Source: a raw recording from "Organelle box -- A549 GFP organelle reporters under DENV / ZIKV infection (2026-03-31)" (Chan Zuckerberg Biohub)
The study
Live human lung adenocarcinoma A549 cells, each well carrying one GFP-tagged organelle marker, were imaged in 3D every 6 h on a spinning-disk confocal, uninfected or infected with Dengue or Zika virus.

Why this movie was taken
It is one field of a systematic collection imaging organelle markers across infection conditions, not chosen for any event. Here the marker is EEA1 (early endosomes) and the well is D3, Zika virus. With this marker there are 9 Zika fields, 9 Dengue fields (C3) and 17 uninfected fields (A3, B3); fields of one well may overlap and are not independent replicates. Left panel: EEA1-GFP, maximum projection that may not span the full cell depth, gamma 0.7, fixed contrast, brightest parts may saturate. Right panel: label-free phase of the same field, one plane. Scale 0.352 µm per pixel. Only 4 frames, at 0, 6, 12 and 18 h after the first; filming began a few hours after virus was added, dose not given. No channel shows which cells are infected. Cells can move, divide or detach unseen between frames. No correction for bleaching, drift or focus.

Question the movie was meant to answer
Do the EEA1-GFP signal and the cells' appearance in phase change over 18 h in a Zika-exposed well, and if so, how do any changes compare with the uninfected and Dengue wells?

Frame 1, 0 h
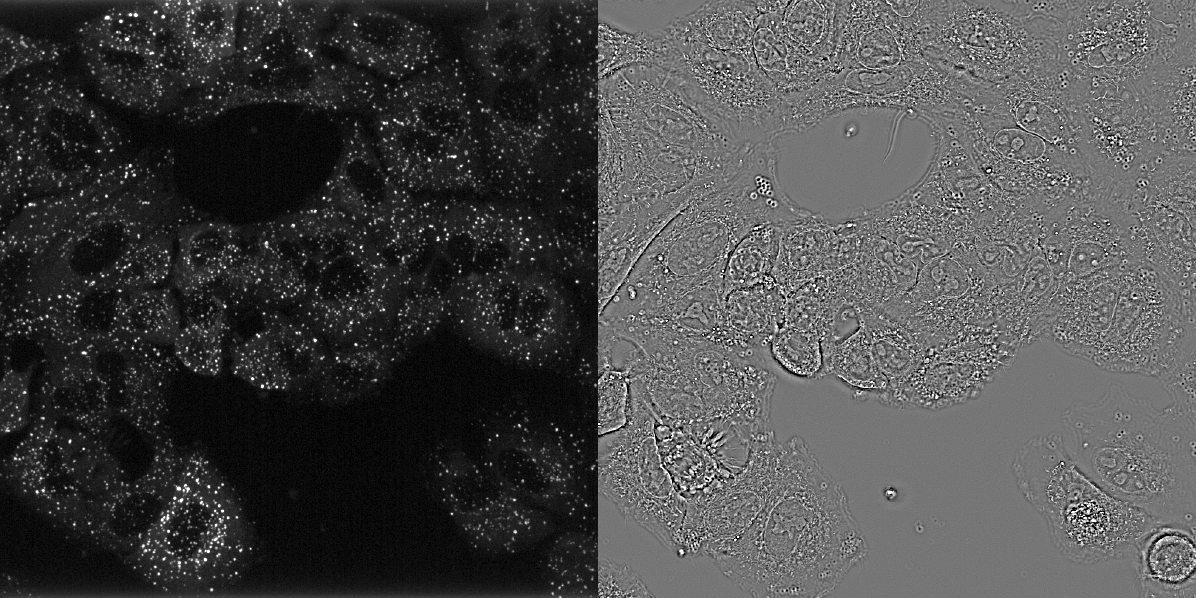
These A549 cells, an epithelial line from human lung, sort incoming cargo through early endosomes marked by EEA1-GFP. EEA1 is a long tether that binds active Rab5 and the lipid PI3P on the endosome membrane, capturing vesicles so they can fuse. Cargo then recycles to the surface or moves on to late endosomes and lysosomes. In Vero cells, Zika virus met EEA1 endosomes within 2-10 minutes of entry and fused a little later, in late endosomes (PMC6500006); it then replicates on ER membranes. Because filming began hours after virus was added, much of the first entry has probably passed, so the movie mainly tests whether later infection disturbs the endosomes or the cells.

At this point the endosomal system looks intact: nearly every cell holds many separate EEA1 puncta scattered through its cytoplasm, over a faint haze that is probably unbound cytosolic protein, with nuclei left dark. One cell at the lower edge of the sheet, with puncta dense around its nucleus, and a group near the upper edge carry larger, brighter puncta than the rest, which could reflect higher expression, greater thickness or a different endosomal state. In phase, most cells are flat and joined into a sheet with open gaps, their nuclei and nucleoli clear. A few are rounded or refractile, either dividing or unhealthy. Widespread cell damage is absent, but that does not show who is infected.

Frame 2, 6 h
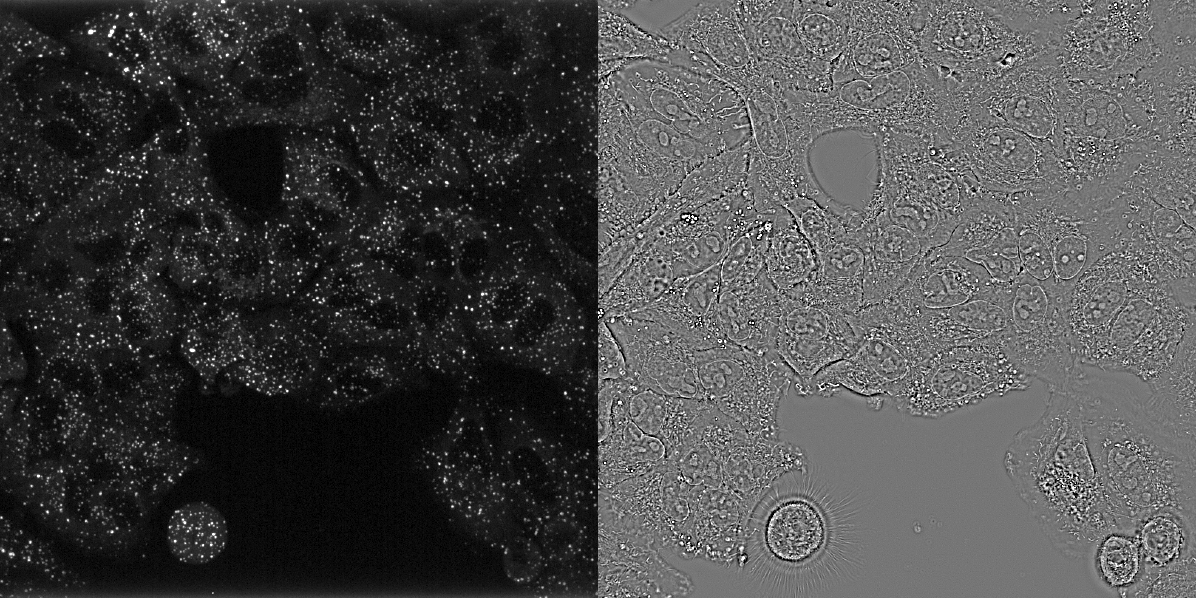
The cells are still closing ranks: bordering cells have spread or moved into the hole within the sheet, cutting its width from nearly 60 µm to about 25 µm, and the outer gap is narrowing too, so adhesion and motility are largely preserved. A thick cell with spiky fibres inside the sheet at 0 h is gone, with flat nuclei in its place. Endosomes remain mostly discrete puncta throughout the cytoplasm, with no sheet-wide loss or clustering of EEA1. The group near the upper edge keeps the larger, brighter puncta it had at 0 h, which suggests a lasting difference between cells rather than a new response.

The bright flat cell at the lower edge is gone, and a round cell with bright puncta sits where its nucleus was. Fine fibres fan out from it to about the outline the flat cell held, so it is probably the same cell, still tethered by retraction fibres. Both mitotic and detaching cells leave such fibres, but in HeLa cells the tips stay at the old margin in mitosis and slip inward during detachment (PMC10165398), which leans toward mitosis here. Its EEA1 is spread across the whole cell with no dark nucleus, which also fits, but projecting through a thick round cell could hide the nucleus. Elsewhere, two smaller round cells lie where there was one, possibly daughters, though a neighbour may have rounded up. Neither change can be assigned to Zika.

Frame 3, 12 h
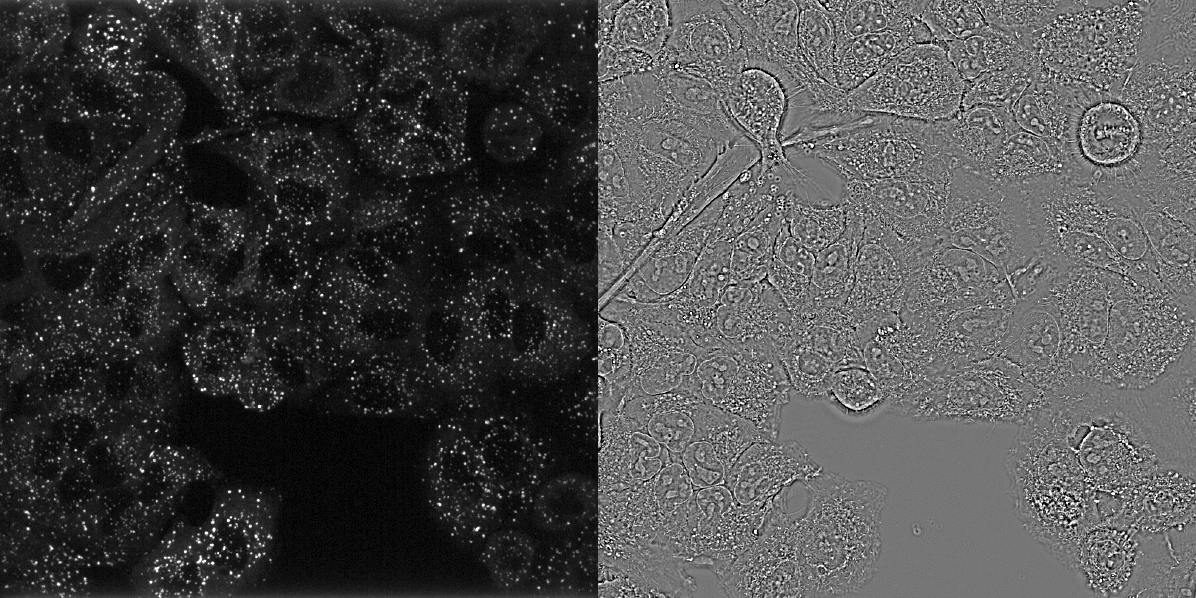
Division and motility continue in this Zika-exposed sheet, and the endosomes still show no common shift. The round, bright-punctate cell at the lower edge has been replaced nearby by flat cells, at least one with similarly bright endosomes. This favours mitosis and respreading over detachment, although the six-hour gap hides the division itself. The two round cells beside the lower right patch have begun to spread, as daughters would, but EEA1 still outlines compact, rounded bodies. In the upper right, a newly rounded cell has a bar across its middle in phase, probably a metaphase plate; its EEA1 puncta remain separate.

Bordering cells have narrowed the hole further, to about 20 µm across, and the outer gap keeps shrinking. Beside the hole, where a flat cell lay at 6 h, one cell now has a thick, club-shaped body near a long, straight process. A straight cell border already ran close to that line at 0 and 6 h, so the process may have formed as cells pulled apart along an existing boundary. The EEA1 haze is stronger over this cell, probably because it is thick, while its puncta are about as dense as elsewhere, so its endosomes do not appear to have lost EEA1. It may be migrating or retracting under stress. Another small cell has rounded at the sheet edge. Elsewhere EEA1 stays punctate, so any Zika effect is not obvious across the sheet; infection may be sparse or spare this compartment.

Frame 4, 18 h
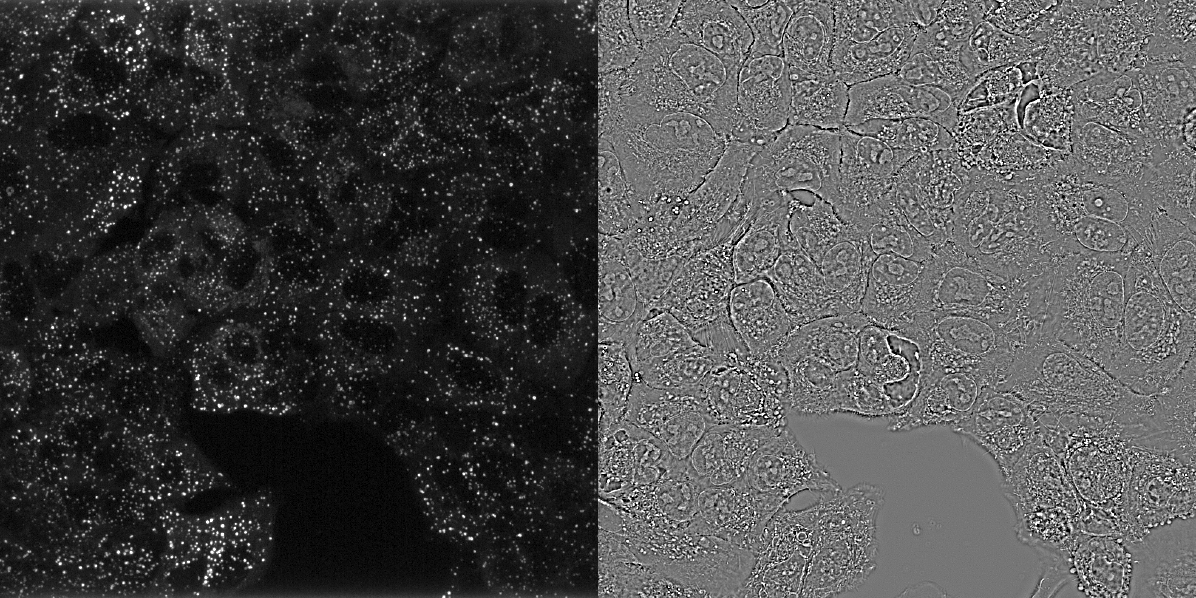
The sheet keeps spreading and sealing. Bordering cells have reduced the internal hole to a small slit, while cells along the lower right broaden their contact with the main sheet and shrink the outer gap to roughly half its 0 h area. The club-shaped cell and its long process are gone, and flat cells with clear nuclei occupy their place. This makes migration or temporary retraction more likely than death, although it could have moved away or detached unseen.

The probable metaphase cell is also gone, and flat cells with clear nuclei now lie at its position, as respread daughters would. Beside them a refractile cluster of thick cells has appeared, but it sits over neighbours that were flat at 12 h, so those cells have more likely thickened or heaped up as space ran out. Another round cell is cut off by the field's edge. The small round cell at the sheet edge has given way to flatter cells with a thick, curved border.

EEA1 remains punctate in most cells. One elongated patch beside the slit, close to the strip where the stretched cell lay at 12 h, now has larger, brighter puncta, perhaps fused or crowded endosomes, while several neighbours show finer puncta over more haze. That variation is local: across the field, puncta density is within 2% of its 0 h value and the typical punctum within about 7% in brightness. This field shows no clear Zika effect on early endosomes or cell health, though a subtle or rare-cell effect remains possible.

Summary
A549 cells sort incoming cargo through early endosomes. There EEA1 binds active Rab5 and PI3P and tethers vesicles for fusion, so discrete EEA1-GFP puncta report membranes that still recruit it. Throughout the movie most cells keep such puncta over a faint cytosolic haze. Puncta size and brightness differ between cells from 0 h onward, but the sheet shows no common loss, clustering or enlargement: puncta density stays at 98-100 per 1,000 µm² of cell area.

The cells remain adherent and motile. They narrow the internal hole from nearly 60 µm to about 25 µm wide by 6 h, further by 12 h and to a slit by 18 h, while the outer gap shrinks at every step to about half its area. Cells round up and flat cells later take their places: a bright-punctate cell at the lower edge is flat at 0 h and probably round at 6 h, with flat cells nearby at 12 h. A probable metaphase cell appears at 12 h, and flat cells hold its place at 18 h. These changes fit continuing division, although no separation of daughters was caught. A club-shaped cell at 12 h is gone at 18 h.

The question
Largely answered for this field, only in part for the wells. Within this field, EEA1 stays punctate from 0 to 18 h; median punctum brightness and haze change by no more than about 7%. Larger, brighter puncta mark a group near the upper edge from 0 h onward and, most clearly at 18 h, a patch beside the hole. In phase, the cells spread and close gaps without widespread rounding, loss or lysis.

A second Zika field, two Dengue fields and two uninfected fields, measured the same way, show overlapping changes: density changed by -13% to +12%, punctum brightness by -7% to +4% and haze by 0 to -5%, with no ordering by infection. All six also gain cell cover, and round or refractile cells occur in uninfected fields too. This field has the most puncta and haze, but already at 0 h, when it was also the most crowded, so that is not a change over time.

The same measure easily detects a simulated halving of puncta brightness, but with few fields, one well per virus and unmarked infection, a small or rare-cell effect cannot be excluded. Filming also began after virus was added, so changes before 0 h would be missed. Nor does a healthy look rule out infection: in one A549 study, impedance began to fall only about 24 h after Zika infection as cells rounded, with cell damage later at lower dose (PMC9431523).

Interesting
1. Cells with large, bright puncta occupy the lower edge throughout, through a probable division, and a group near the upper edge keeps them too. Daughters may inherit high EEA1-GFP expression or an endosomal state. Confidence is moderate for the pattern and low for lineage. Frequent imaging with tracking, plus endogenous EEA1 and Rab5 staining, would separate these.

2. Fine lines radiate from the round cell at 6 h to about the outline the flat cell held at 0 h, probably retraction fibres. Daughters respread along such fibres into the mother's footprint (PMC7614879). Detaching cells form them too, but in HeLa cells the tips then slip inward, whereas in mitosis they stay put (PMC10165398), so the reach seen here leans toward mitosis. Confidence is moderate. Imaging membrane and DNA markers every few minutes would test it.

3. A few cells show finer, dimmer puncta over smooth haze. An uninfected field has such cells at 0 and 18 h, with puncta about half as bright as is typical for that field, so the state does not require Zika. Lower PI3P or Rab5 activity, low expression or cell thickness could each produce it. Confidence is moderate that it is not virus-specific and low for the cause. Full z-stacks with a PI3P probe would test this, and viral antigen staining would show whether infection makes it commoner.

